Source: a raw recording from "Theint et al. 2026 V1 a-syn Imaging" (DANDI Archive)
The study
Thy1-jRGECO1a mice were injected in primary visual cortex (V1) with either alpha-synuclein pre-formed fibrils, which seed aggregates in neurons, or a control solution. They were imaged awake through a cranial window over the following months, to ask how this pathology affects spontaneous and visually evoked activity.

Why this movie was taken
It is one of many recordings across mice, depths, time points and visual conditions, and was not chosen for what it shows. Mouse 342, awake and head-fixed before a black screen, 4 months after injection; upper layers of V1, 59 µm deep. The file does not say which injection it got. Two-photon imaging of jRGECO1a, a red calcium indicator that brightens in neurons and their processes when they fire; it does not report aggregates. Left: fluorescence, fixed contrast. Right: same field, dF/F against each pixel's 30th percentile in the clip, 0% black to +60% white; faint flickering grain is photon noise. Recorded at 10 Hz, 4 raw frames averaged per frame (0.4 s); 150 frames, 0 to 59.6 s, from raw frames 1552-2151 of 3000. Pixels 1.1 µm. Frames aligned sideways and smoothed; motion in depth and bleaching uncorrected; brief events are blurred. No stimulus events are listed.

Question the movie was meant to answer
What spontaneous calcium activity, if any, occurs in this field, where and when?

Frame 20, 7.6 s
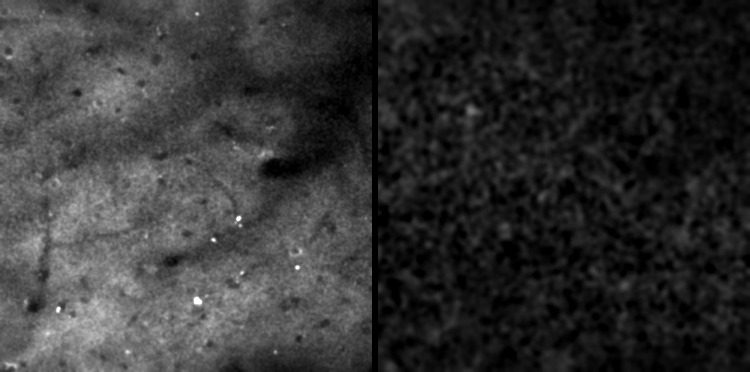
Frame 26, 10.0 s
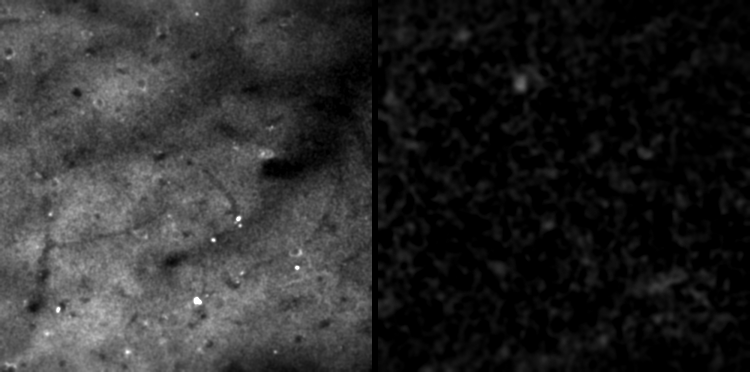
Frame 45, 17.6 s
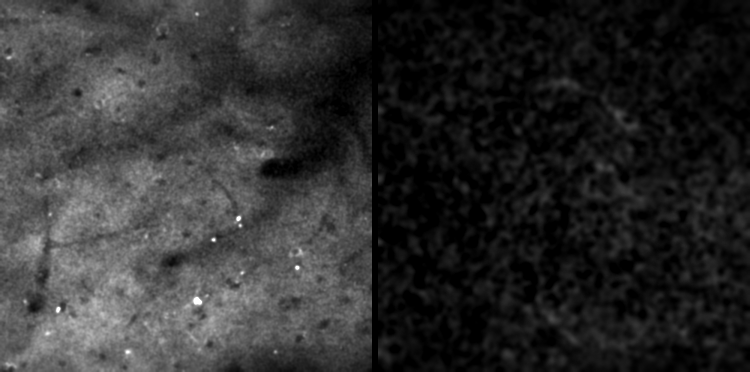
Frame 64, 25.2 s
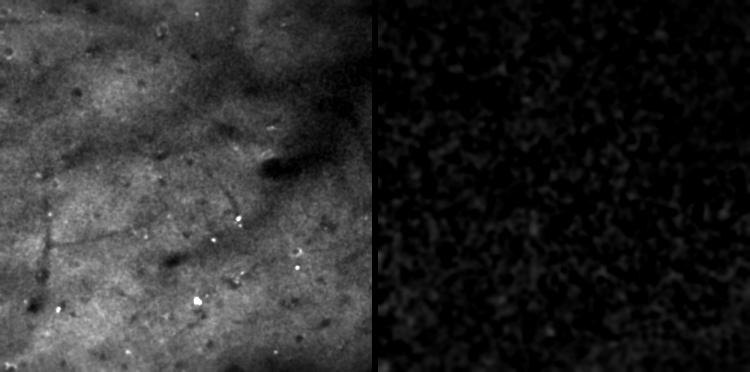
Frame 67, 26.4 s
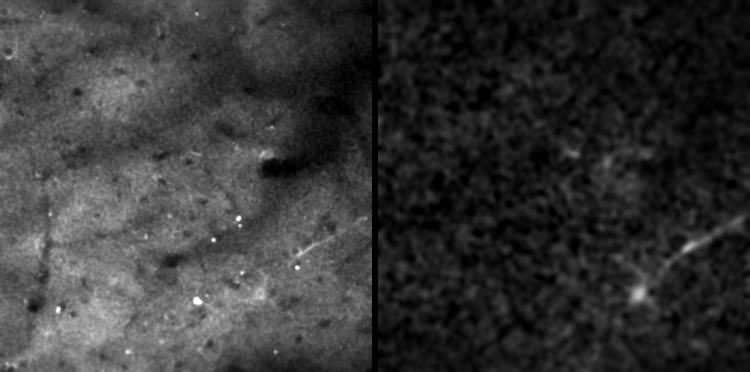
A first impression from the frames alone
The mid-field site is probably two or three adjacent structures with different firing partners. The notes pair 'the mid-field site' with both the low-field site and the upper-field ring. Comparing close-ups, the signal at 3.2 s (with the low-field site) sits roughly one cell diameter away from the elongated signal at 8.4 and 56.8 s (with the upper ring). At 33.2 s the brightest part extends from one position toward the other. A third node, about 30 µm to the side, joins the elongated one at 28.8 and 40.8 s. Inference: neighbouring cells or neurites belong to different co-active groups, or one hub joins several groups in turn. Lumping them would create false or diluted correlations.

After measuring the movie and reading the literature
One flickering spot is really two neighbouring sources
A spot in the visual cortex of an awake mouse that seems to fire with different partners is two neighbouring structures about 10 µm apart, probably two nerve cells, which lit up separately in most of seven events in one minute.

What could not be tested comes first: no z-stack, only one minute of a five-minute recording, 0.4 s frames, and the source paper could not be opened. So separate sources can be shown; separate cells and stable firing groups cannot.

The patch in the middle of this shallow V1 field holds more than one active element. At 3.2 s a small ring with a short process lights up (A). At 8.4 and 56.8 s an oblique pair of spots does so instead (B), about 10 µm away. A third ring (C) appears 33 µm to the side at 28.8 and 40.8 s. Image shift was at most 0.15 px against an offset of 9.3 px.

Seven A/B events were counted. With templates that never included the tested event, 5 of 7 are cleanly one source (two A, three B), one is mainly B with a weaker A term (z 18.0 and 3.8), and one, at 33.2 s, is both. Raw patches agree: A's ring rises 34% at 3.2 s while B's left spot does not rise, and at 57.2 s B's left spot rises 69% while A's ring does not. The edges overlap: B's right spot rises up to 26% in A's first event and A's process up to 37% in B's largest, which is why unmixing is needed.

Depth motion does not explain the offset: B alone at 8.4 s and both together at 33.2 s occur at normal focus. It may have changed B's amplitude at 56.8-57.2 s, when the whole field changed. Two neurons is the likeliest reading, from the ring shape and spacing, but soma and dendrite of one neuron remains possible at about 10%.

The partner claim is weaker. A overlaps the low-field site in 3 of 3 events (corrected p 0.015), although that site fires twice without A. B overlaps the upper ring in 3 of 5 (corrected p 0.12, not significant). Correlations point the same way (A-low 0.48, A-ring -0.05; B-ring 0.68, B-low 0.06) and persist when any one event is removed, but B-ring drops to 0.26 without the last. The pairs were picked from this same clip. A lumped region shows both partners at lower values (0.33 and 0.54), the dilution the first reader expected. B was up in both C events, but C was silent in four of five B events.

None of this is new. Adjacent sites with unrelated timing appear in both other movies opened (noisy counts); false transients from neighbours and their unmixing are established (PMC8815790), as are V1 cells with different co-active groups (PMC8376248). Averaging and smoothing would merge two sources, not create them. The practical advice is to draw separate regions here. The injection is unknown, so nothing follows about alpha-synuclein.

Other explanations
1. Sideways registration residue: shift at most 0.15 px vs 9.3 px offset, and both sources lit together at 33.2 s. Under 1%.
2. Motion in depth exposing different slices of one cell. For: at 56.8-57.2 s the field changes (similarity to mean z -3.7, -3.5; global brightness z 3.4, 2.7), also lower similarity in frames 103, 104 and 130 (z -2.1 to -2.5); B correlates -0.31 with the focus measure. Against: B alone at 8.4 s (z -0.6) and A with B at 33.2 s (z 0.0) occur at normal focus, A's correlation with focus is 0.01. About 4%; it can still have altered B's amplitudes and its ring correlation.
3. Soma and dendrite of one neuron with branch-specific events. For: one plane only, B could be a process, footprints touch. Against: each is strong while the other's non-overlapping part is flat. About 10-12%.
4. One hub joining several groups in turn. Against: 5 of 7 events are one-source. About 3%.
5. B and C as a unit. For: B is up in 2 of 2 C events. Against: C is silent in 4 of 5 B events; r 0.16, p 0.09. Undecided coincidence.

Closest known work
Nearest opened: PMC8815790 (TUnCaT; passages read). Same: neighbouring sources put false transients into a neuron's trace and can mislead conclusions; true and false transients are told apart by spatial profile. Differs: an algorithm paper on other data. Left as new: only that this particular spot needs splitting.
PMC8376248 (Perez-Ortega et al.; passages read): spontaneous V1 ensembles in awake mice by circular-shift coactivity; about 50% of neurons in one stable ensemble, under 20% in several. Differs: GCaMP6, layer 2/3, tracked for weeks.
PMC8643497 (passages read): pairwise correlations in S1 after striatal fibril seeding; no adjacent-cell question seen in the passages read.
PMC5823956 (FISSA) and PMC5871355 (CNMF-E): abstracts only; separation of neighbouring or overlapping signals.

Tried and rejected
- Registration shift: rejected. Focus change: rejected for the offset, kept as a caution for B's amplitudes.
- B as two independent spots: rejected, r 0.87.
- Template circularity (a check used frames 9-10 and 143-144 for both): replaced by leave-one-event-out templates; result holds, with an A term of 3.8 in frames 142-145.
- Seed maps: best distant match of A is the low-field site, 0.49 vs null 95th percentile 0.47 (marginal; the site near (88,32) also reaches 0.38); of B the upper ring, 0.68 vs 0.47; of C 0.41 vs 0.42, not significant. B-vessel r 0.30, uncorrected p 0.04, not accepted.
- First blind pair detector missed the A-B pair, so its counts are not used; the looser one finds it (r -0.09, 0.00).
- Not possible: full 3000 raw frames at 10 Hz, z-stack.
- Processing: 4-frame averaging and 1 px smoothing blur onsets and join the A and B edges but would not create two centres 9 px apart; smoothing would merge them. A single optical plane can hide a connection in depth. The one-minute excerpt limits the event counts, and 0.4 s frames cannot order A and B finely at 33.2 s.

